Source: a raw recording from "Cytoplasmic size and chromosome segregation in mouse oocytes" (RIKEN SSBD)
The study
The authors artificially decrease or enlarge the cytoplasm of mouse oocytes, film controls alongside, and ask whether cytoplasmic size affects the spindle, which has no centrosomes, and chromosome segregation in meiosis I.

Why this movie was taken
It is one recording of many, made to compare oocytes with halved, doubled or control cytoplasm. Which of these this oocyte is was not recorded, nor was its stage at the first frame. Left panel: confocal fluorescence, a maximum projection of 11 planes 4 µm apart, so depth is lost. Green (EGFP channel) is probably spindle microtubules and magenta (mCherry channel) probably chromosomes; both are inferred, as the archive names no markers. Right panel: transmitted light, middle plane only. Each panel is 53 µm wide and may not hold the whole cell. 200 frames, about 5.03 min apart, 0 to 1000 min; 26 are missing and black. Whole-field jumps are probably the microscope re-centring on the chromosomes. Images are smoothed (gamma 0.8), contrast is fixed for this movie alone, and bleaching is uncorrected.

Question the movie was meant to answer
How do the spindle and chromosomes of this oocyte change over time in meiosis I, for comparison across cytoplasmic sizes?

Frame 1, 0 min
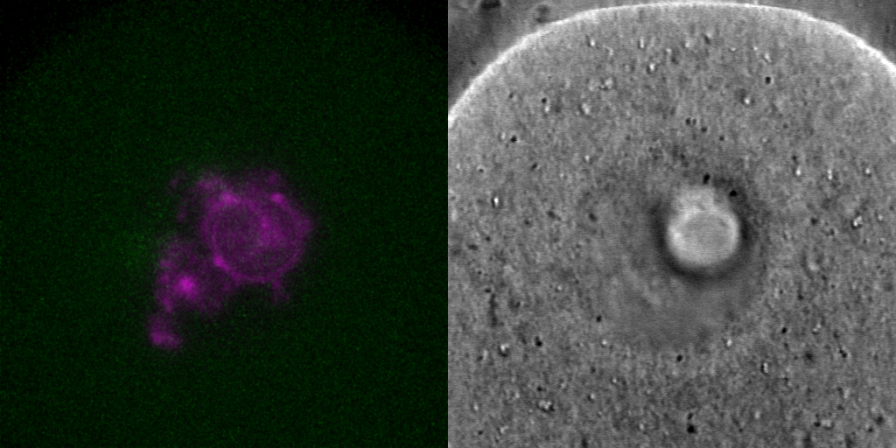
This is a mouse oocyte, a very large cell that will divide its chromosomes by meiosis I. In a growing follicle such oocytes wait in prophase I, with homologous chromosomes paired as 20 bivalents inside a large nucleus, the germinal vesicle. On release from arrest, Cdk1 activation normally breaks down the nuclear envelope. Microtubules then grow from many acentriolar organising centres and around chromatin, sort into a bipolar spindle over hours, and align the bivalents. The spindle migrates to the cortex, where homologues separate and one set leaves in a small polar body. The experiment asks whether cytoplasmic volume, which sets how much nuclear and spindle material is diluted or available, alters this assembly and its fidelity.

The oocyte now appears to be in late prophase I, at or just before envelope breakdown. A prominent nucleolus persists within a granule-poor nuclear zone. The probable chromatin label rings that nucleolus, as in the surrounded-nucleolus state of fully grown, competent oocytes, and trails into clumps and strands, which may be condensing bivalents. No sharp nuclear rim is resolved, so I cannot say whether the envelope is intact. The probable microtubule reporter is diffuse through the cytoplasm, with at most a faint haze beside the nucleus, so no spindle has formed.

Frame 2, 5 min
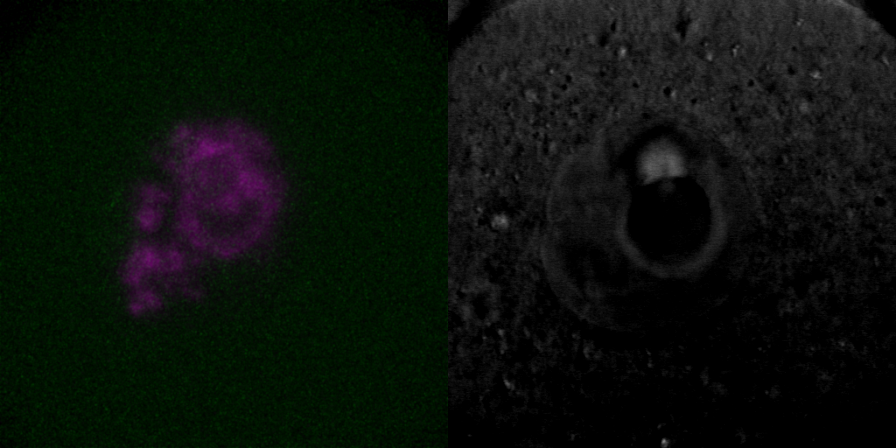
The oocyte is most likely still in prophase I, with its germinal vesicle intact. Transmitted light now resolves a smooth, nearly circular boundary about 25 µm across around granule-poor nucleoplasm. That makes an unbroken nuclear envelope more likely than the first note could say, and all the chromatin label falls within this outline. If the envelope is closed, it would still be keeping cytoplasmic tubulin away from the chromatin, which fits the diffuse microtubule reporter and absence of a spindle.

The chromatin keeps its surrounded-nucleolus arrangement, wrapping the nucleolus while separate clumps lie toward one side of the nucleus. The nucleolus now looks like a large round body with a smaller one against it, perhaps two nucleolar bodies touching or overlapping in depth. The chromatin's softer, dimmer look and the nucleolus's reversed contrast probably reflect a focus shift, so I would not read decondensation or nucleolar disassembly into this single interval.

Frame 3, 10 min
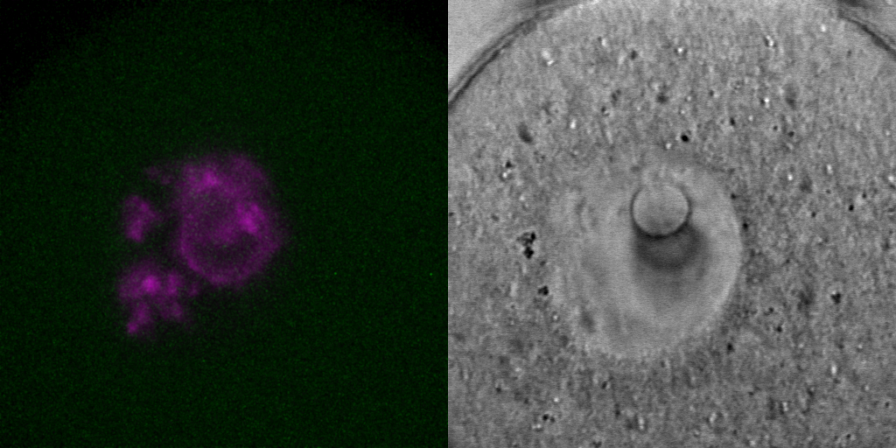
The oocyte still appears to be in late prophase I, with no sign of spindle assembly: the probable microtubule reporter stays diffuse, with no asters or bundles around the chromatin. The granule-poor nucleoplasm keeps roughly its earlier extent, and cytoplasmic granules have not invaded it. Its edge is fairly clear on the nucleolar side but ragged opposite, where a smooth rim was visible at 5 min. This could be early envelope breakdown, but the focal plane has evidently moved, so I would not time breakdown from it.

A sharp body about 7 µm across now stands against a larger, blurred one, supporting two adjoining nucleolar bodies at different depths. Both lie within the chromatin ring, so the nucleolus persists and the apparent change in its size is probably optical. The separate chromatin clumps look more compact and distinct than at 5 min. They may be bivalents condensing as Cdk1 activity rises, but sharper focus could explain this equally well.

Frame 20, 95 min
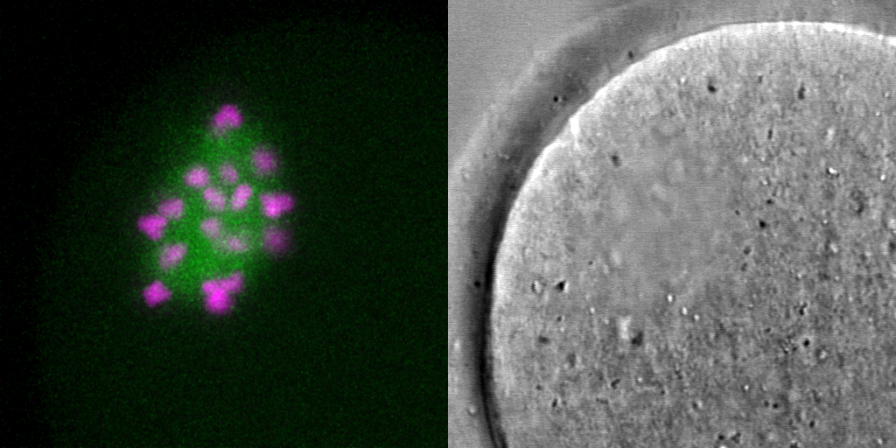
The oocyte has resumed meiosis and is now in prometaphase I, building a spindle around condensed chromosomes. Envelope breakdown fell between 25 and 30 min: a smooth-rimmed nucleus with two clearly separate nucleolar bodies is present at 25 min, and by 30 min both bodies and the rim are gone, leaving a vague granule-poor patch. The ragged edge at 10 min therefore did not mark breakdown.

The chromatin turned much brighter at 30 min and drew into a tight cluster by 40 to 45 min. The microtubule reporter began to concentrate around it near 45 min, some 15 to 20 min after breakdown, and climbed steeply to about 65 min. This lag is expected if Cdk1 activity and chromatin-generated Ran-GTP promote nucleation once nuclear and cytoplasmic contents mix.

As the microtubule mass grew, the chromosomes spread through and around it. About 16 bodies are now distinguishable, probably bivalents, with others overlapping. Microtubule growth and motors are probably pushing them apart. The mass is lengthening to roughly 25 µm, but I see no focused poles or metaphase plate, so bipolarity is not established. The chromosomes' projected distance from the nearest cortex falls from about 27 µm at 10 min to 20 µm at 30 min and 17 µm now, so they have probably moved off centre, although turning of the cell could contribute. The granule-poor zone around the mass suggests that the spindle excludes large organelles.

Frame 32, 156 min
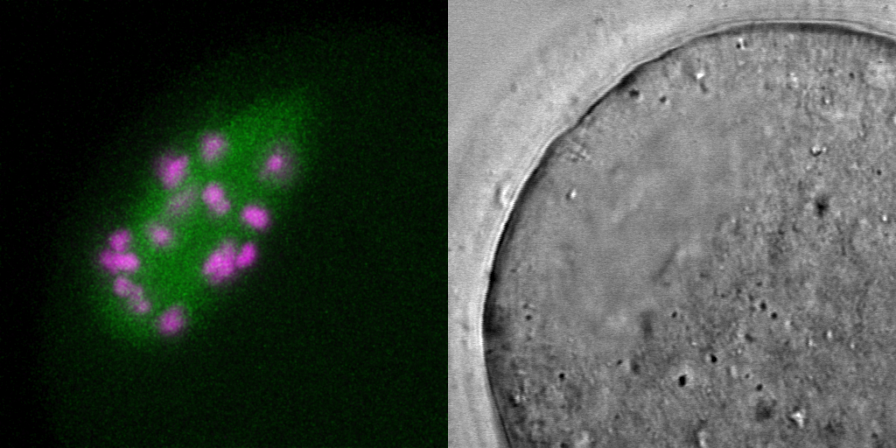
The oocyte is converting its microtubule mass into an elongated, probably bipolar spindle while still in prometaphase I. The mass lengthens mainly between 106 and 146 min, from about 25 to nearly 40 µm in projection, then changes little by 156 min. It gains little or no width, so this is directional extension, probably driven by kinesin-5 sliding antiparallel microtubules apart as organising centres sort toward opposite ends. The granule-poor zone stretches along the same axis, supporting continued organelle exclusion.

The bivalents shift from being scattered through the mass toward its flanks, leaving a microtubule-rich core by 146 min. In other mouse oocytes, chromosomes move outward on the forming spindle and gather into an equatorial belt. Here they still span much of its length, leaving one tapering end bare while several lie near the broader opposite end, so congression is incomplete. The axis lies nearly parallel to the nearest cortex. The chromosomes end about 14 µm beneath that cortex in projection, against about 17 µm at 95 min, so any approach is slow and sideways, not pole-first.

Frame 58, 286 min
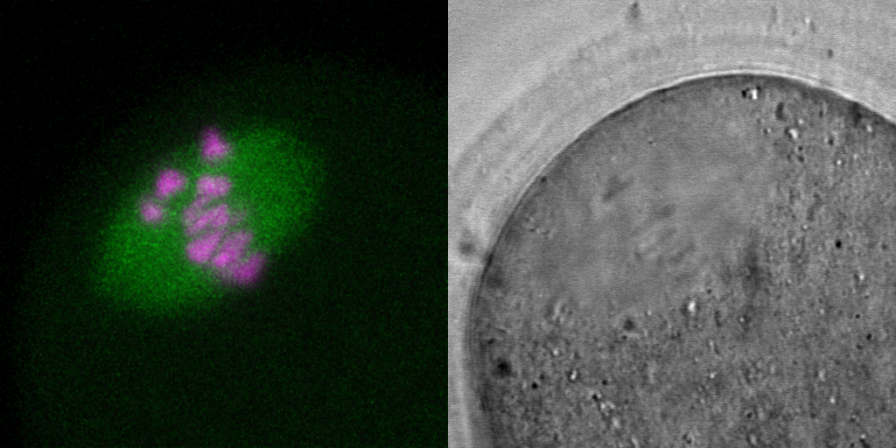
The oocyte's bivalents congress to a belt midway along the spindle, bringing it close to metaphase I. At 176 min a few still lie near either end. By 201 min they form a loose, transverse band, which tightens through 241 and 266 min. Several lengthen parallel to the spindle axis, one into a thin streak at 201 to 221 min. This suggests that kinetochores of paired homologues are being pulled toward opposite poles while chiasmata hold them together, which strengthens the case for bipolarity. No two separating sets appear, so this is probably not anaphase.

Alignment is not stable: by 286 min two bivalents lie about 5 to 8 µm off the belt toward one pole, at its cortical edge. They may have lost or be correcting attachments, but their fate is still open. The spindle shortens slightly in projection to about 33 µm, with blunter ends, from pole remodelling or tilt. It stays roughly parallel to the cortex, without clear migration.

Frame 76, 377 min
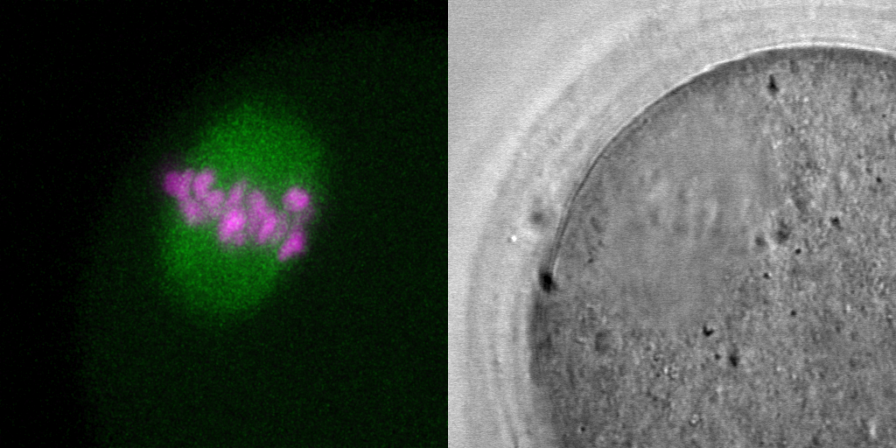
The oocyte brings its stray bivalents back to the spindle equator and forms a recognisable metaphase I plate, settling the question left open at 286 min. The two outliers are still off the belt at 302 min, when another body lies toward the same pole at the opposite flank. By 332 min all have joined a transverse plate about 17 µm long. Their return suggests that faulty attachments were corrected, probably through Aurora kinase activity and renewed pulling or pushing toward the equator.

The plate remains dynamic: it is narrow at 362 min except for one bivalent projecting poleward, then looks looser and more staggered at 377 min. No two separating sets appear, so homologues probably remain joined.

The spindle stays blunt-ended and swings by roughly 40°, mostly after 362 min. The granule-poor zone turns with it and the axis remains roughly parallel to the nearest cortex, so whole-cell rotation is likely. Projected length falls to about 27 µm, but tilt could explain this and the looser plate.

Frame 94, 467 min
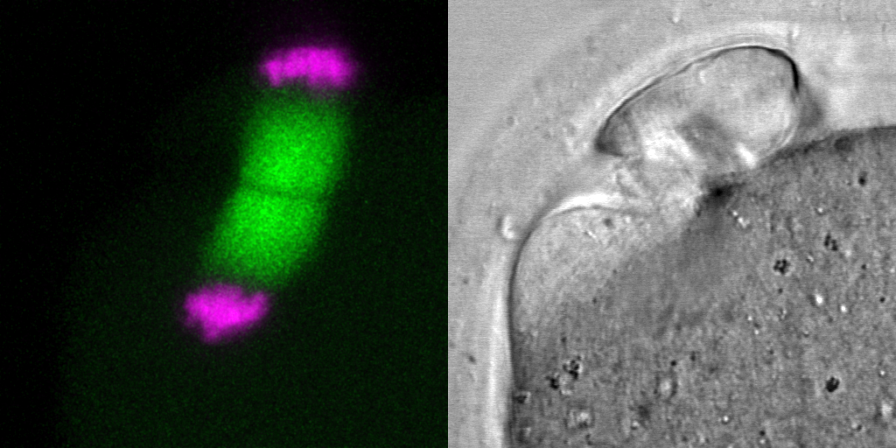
The oocyte passes from metaphase I into anaphase I and begins cytokinesis. One bivalent lies about 6 to 7 µm off the plate toward the cortical pole from 427 to 437 min, but by 442 min no separate body remains, so it has most likely rejoined. By 447 min two chromosome sets already stand about 16 µm apart, widening to 22 µm at 452 min and 30 µm at 467 min. Anaphase therefore began between 442 and 447 min, when APC/C had probably activated separase to cut arm cohesin and resolve the chiasmata. No laggard shows between the sets, though whether the late bivalent was correctly attached is unknown.

The spindle becomes a bright midzone, suggesting denser microtubule bundling and sliding. A thin dark line across it, clear by 462 min, probably marks crowded antiparallel overlap that excludes the reporter.

The sets separate on a spindle that still lies nearly parallel to the cortex. At 447 min a clear, granule-poor bulge rises over each half, with a cleft facing the midzone between them. In meiosis II anaphase of mouse eggs, Ran and Cdc42 signalling from each chromosome set draws out such paired protrusions while RhoA drives the furrow between them (PMC8448345); a similar mechanism is likely here. By 467 min one set has moved out into the larger protrusion, the forming polar body, while the other stays inside, so the spindle is starting to tip outward.

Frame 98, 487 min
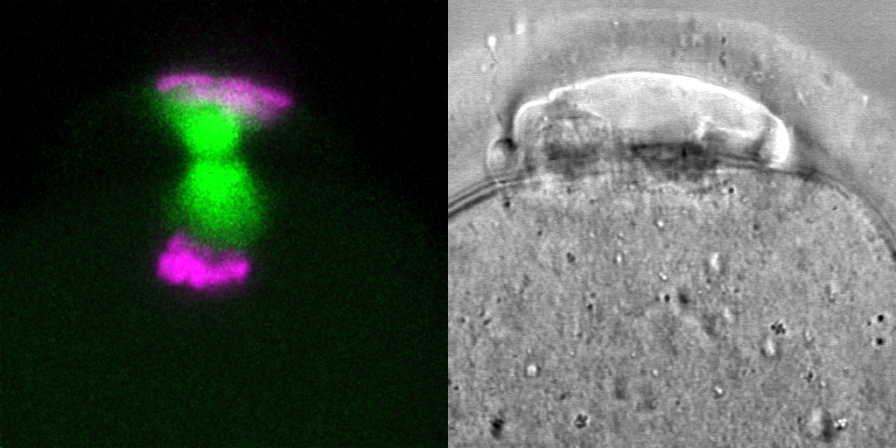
The oocyte is in late anaphase I to telophase I, and its spindle has turned from lying along the cortex to standing perpendicular to it, which sends one chromosome set outward and keeps the other inside. Its axis is about 65 to 70° from the cell's radius until 462 min, then swings to within about 10° by 487 min. The second clear bulge collapses in step, gone by 477 min. In meiosis II anaphase the same sequence follows when furrow ingression makes two equally attracted chromosome sets unstable (PMC8448345), so a similar symmetry break probably acts here.

The cytokinetic ring is squeezing the midzone: the waist narrows from about 10 to 6 µm, giving an hourglass shape. Actomyosin contraction probably packs antiparallel microtubules together, so the reporter brightens on both sides of the thin dark overlap line, which persists at the waist. A continuous microtubule bridge shows that abscission is not complete.

Separation has stopped increasing: the sets stay about 30 µm apart until 472 min, then measure about 25 µm at 477 and 21 µm at 487 min. The polar body is flattening into a broad cap about 33 µm wide beneath the zona, probably pressing its chromosomes inward, and they spread into a thin sheet about 16 µm wide. The retained set stays compact, with no laggard visible.

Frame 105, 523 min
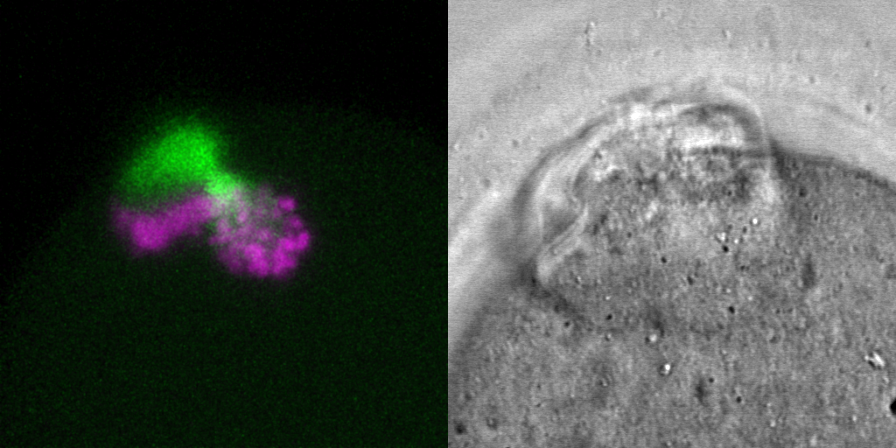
The oocyte is in late telophase I, dismantling the spindle on its own side while a narrow bridge still joins it to the polar body. The waist narrows to about 4 µm by 503 min and the dark overlap line is lost, consistent with compaction into a midbody; abscission is not evident. Between 503 and 523 min the oocyte-side microtubules shrink and dim, while a broad cap persists in the polar body. Faint signal among the retained chromosomes may be residual or early meiosis II microtubules.

The retained set opens from a bar into a rosette about 11 µm wide with individual chromosomes distinguishable. They stay condensed, with no nucleus forming, as expected for direct entry into meiosis II. Tilt also contributes: the polar body's outline comes to overlie the oocyte.

By 503 min the polar-body chromosomes flank the microtubules, with the cap beyond them, then gather on one side. Tilting a straight spindle cannot reverse that order, so its polar-body half has probably bent, or its chromosomes have been displaced inside the flattened polar body.

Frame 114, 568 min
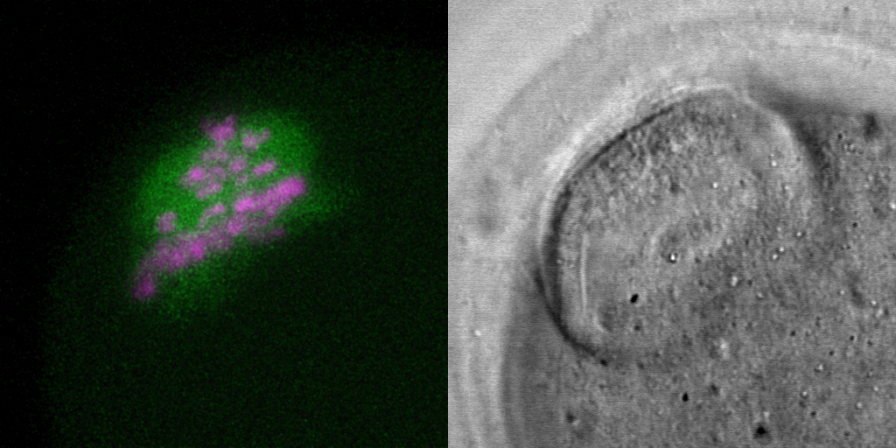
The oocyte is entering meiosis II, probably prometaphase II, and nucleating new microtubules around its retained chromosomes while the old anaphase spindle is dismantled. From 523 to 543 min the rosette loosens from about 11 to at least 17 µm, and microtubule signal grows among its chromosomes. The faint signal at 523 min was therefore probably early meiosis II assembly. Renewed Cdk1 activity and chromatin-generated Ran-GTP would explain this growth; microtubule pushing may separate the chromosomes, although rotation also opens the view. No bipolar axis is evident.

The polar-body cap dims steadily to 543 min, with the bridge no longer distinct, so its stable midzone bundles are probably depolymerising; abscission remains unproven. The polar-body chromosomes persist as a lengthening sheet, lumpier by 563 min, with no nucleus forming in either cell.

From 553 min the two sets overlap in projection as the cell turns, so by 568 min I cannot assign the broad microtubule haze, or every chromosome, to one cell.

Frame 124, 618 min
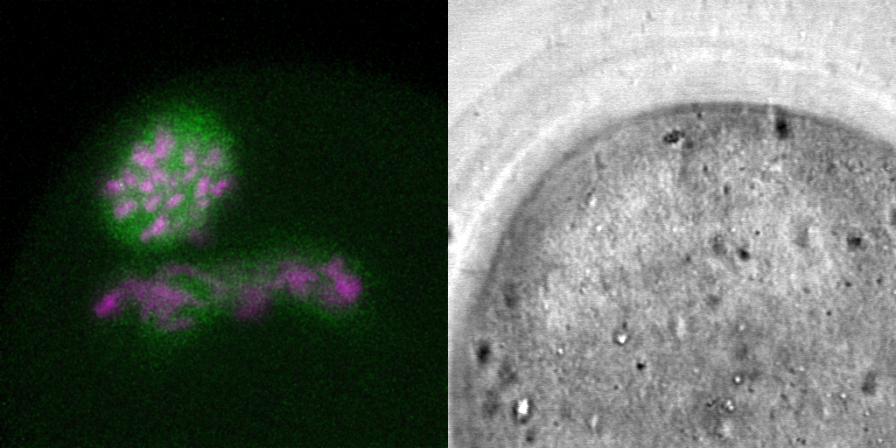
The oocyte has built a bipolar meiosis II spindle and brought most of its chromosomes to the equator, approaching or reaching metaphase II. As the two sets separate in projection, most of the unassigned haze at 568 min proves to surround the retained set. By 583 min it is an ellipse about 26 µm long, crossed midway by a chromosome band, with one faint body off the plate. Dyads lengthening along the axis at 593 min suggest sister kinetochores under tension.

The spindle then appears round by 603 to 608 min, with about 18 chromosomes spread across a 13 µm disc. This matches the earlier plate seen end-on better than lost alignment. The polar-body chromosomes, initially nearly parallel to the spindle, stay side-on, so the spindle probably rotated relative to them. No sister separation is visible.

The polar-body chromosomes lengthen from about 24 to 31 µm in projection, within sparse microtubules and without a clear bipolar spindle. Their increasingly blurred, uneven sheet may reflect chromatin loosening or depth.

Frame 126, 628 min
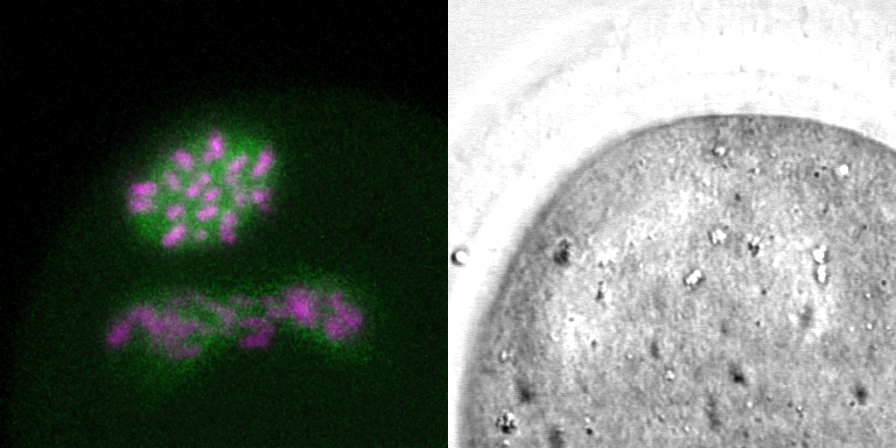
The oocyte is holding its meiosis II spindle at or near metaphase II, most likely settling into the arrest in which Emi2 restrains APC/C until fertilisation in mouse oocytes. The movie is still too short to show that arrest. About 17 to 20 chromosome bodies lie across a disc about 17 by 14 µm, and no two sister sets appear. Twenty dyads are expected, but overlap prevents an exact count, so correct segregation in meiosis I remains unproven.

Microtubules that extended obliquely beyond the chromosomes at 618 min now almost coincide with the disc, supporting an end-on view down the spindle. The disc's wider, better-resolved look therefore probably reflects further rotation, not plate loosening. The faint body beside the disc at 618 min is no longer distinct; it may have joined the plate or be hidden.

The polar-body chromosomes remain an uneven sheet about 30 µm long among sparse microtubules, with neither spindle nor nucleus evident. The gap between the two sets widens by about 4 µm in projection, probably through turning.

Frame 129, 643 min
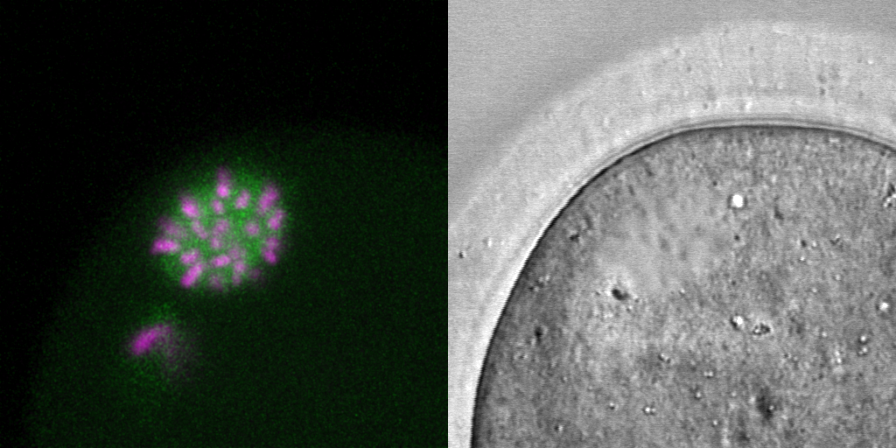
The oocyte keeps its meiosis II spindle and aligned chromosomes, as expected if it is holding at metaphase II. Seen nearly end-on, about 20 chromosome bodies cover a disc roughly 15 µm across, close to the expected 20 dyads, although overlaps or separately visible arms could still disguise a gain or loss. Many peripheral bodies point outward like spokes, as if their arms are being pushed to the rim while kinetochores remain on spindle fibres. No sister sets separate.

Transmitted light now shows a granule-poor zone matching the spindle's position, so organelle exclusion persists in meiosis II. The spindle lies inside the oocyte, several micrometres from its sharply focused side cortex.

The polar-body chromosomes are still a long, uneven sheet at 633 min, but only one end remains at 643 min. Surrounding microtubule signal disappears with them and the focal plane has clearly moved, so they probably left the imaged depth; rapid chromatin degradation is unlikely.

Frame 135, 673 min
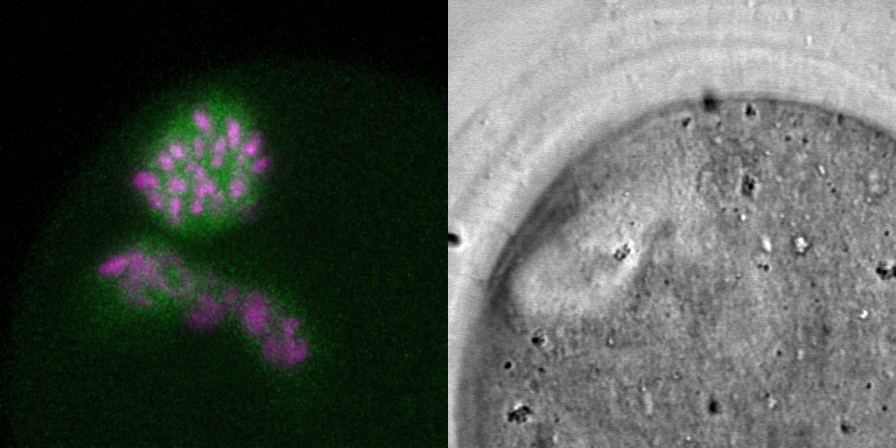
The oocyte is still holding its meiosis II spindle with chromosomes aligned. The plate has now lasted about an hour without sister separation, strengthening the case for metaphase II arrest. About 20 chromosome bodies stay spread over a disc roughly 16 µm across, and their small rearrangements show no lasting loss of alignment. At 673 min microtubules extend past the disc on two opposite sides and several dyads look longer along that direction, so the spindle has probably tilted slightly from its end-on view.

The polar-body chromosomes return to view, partly from 653 min and along about 27 µm by 668 min. This confirms that they had left the imaged depth and not been degraded. One end is still a compact rod, while the rest is lumpy and diffuse among sparse microtubules. They have not formed a plate or bipolar spindle, and no nucleus is resolved. A rimmed, granule-poor oval appears over their cortical end by 673 min, probably part of the flattened polar body, or the oocyte surface indented by it, coming into focus.

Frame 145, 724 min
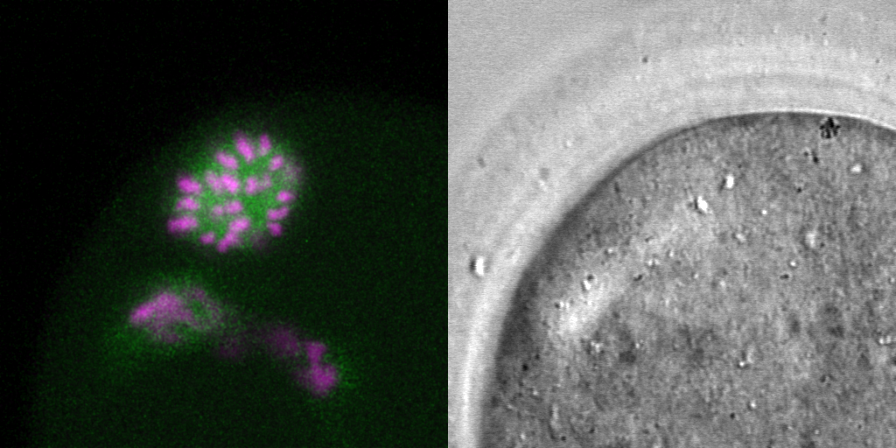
The oocyte is holding a stable meiosis II spindle, and with roughly 100 to 140 minutes now passed without sister separation, metaphase II arrest is the most likely state. In mouse eggs, Emi2 restrains APC/C and cohesin keeps sisters paired until fertilisation. About 20 bodies still fill a disc roughly 15 by 14 µm. Dyads shift slightly within it, but none leaves the plate for good. Microtubules that projected past the disc at 673 min largely coincide with it from 698 min and fill the gaps between dyads, so the slight tilt has reversed and the view is again down the spindle.

The polar-body chromosomes look broken in the middle at 698 min, continuous at 714 min and faint there again at 724 min, as focus shifts, so this is not fragmentation. The rimmed oval also fades and partly returns, which fits a flattened polar body lying near the edge of the imaged depth. Its chromatin remains diffuse, with no plate or nucleus resolved.

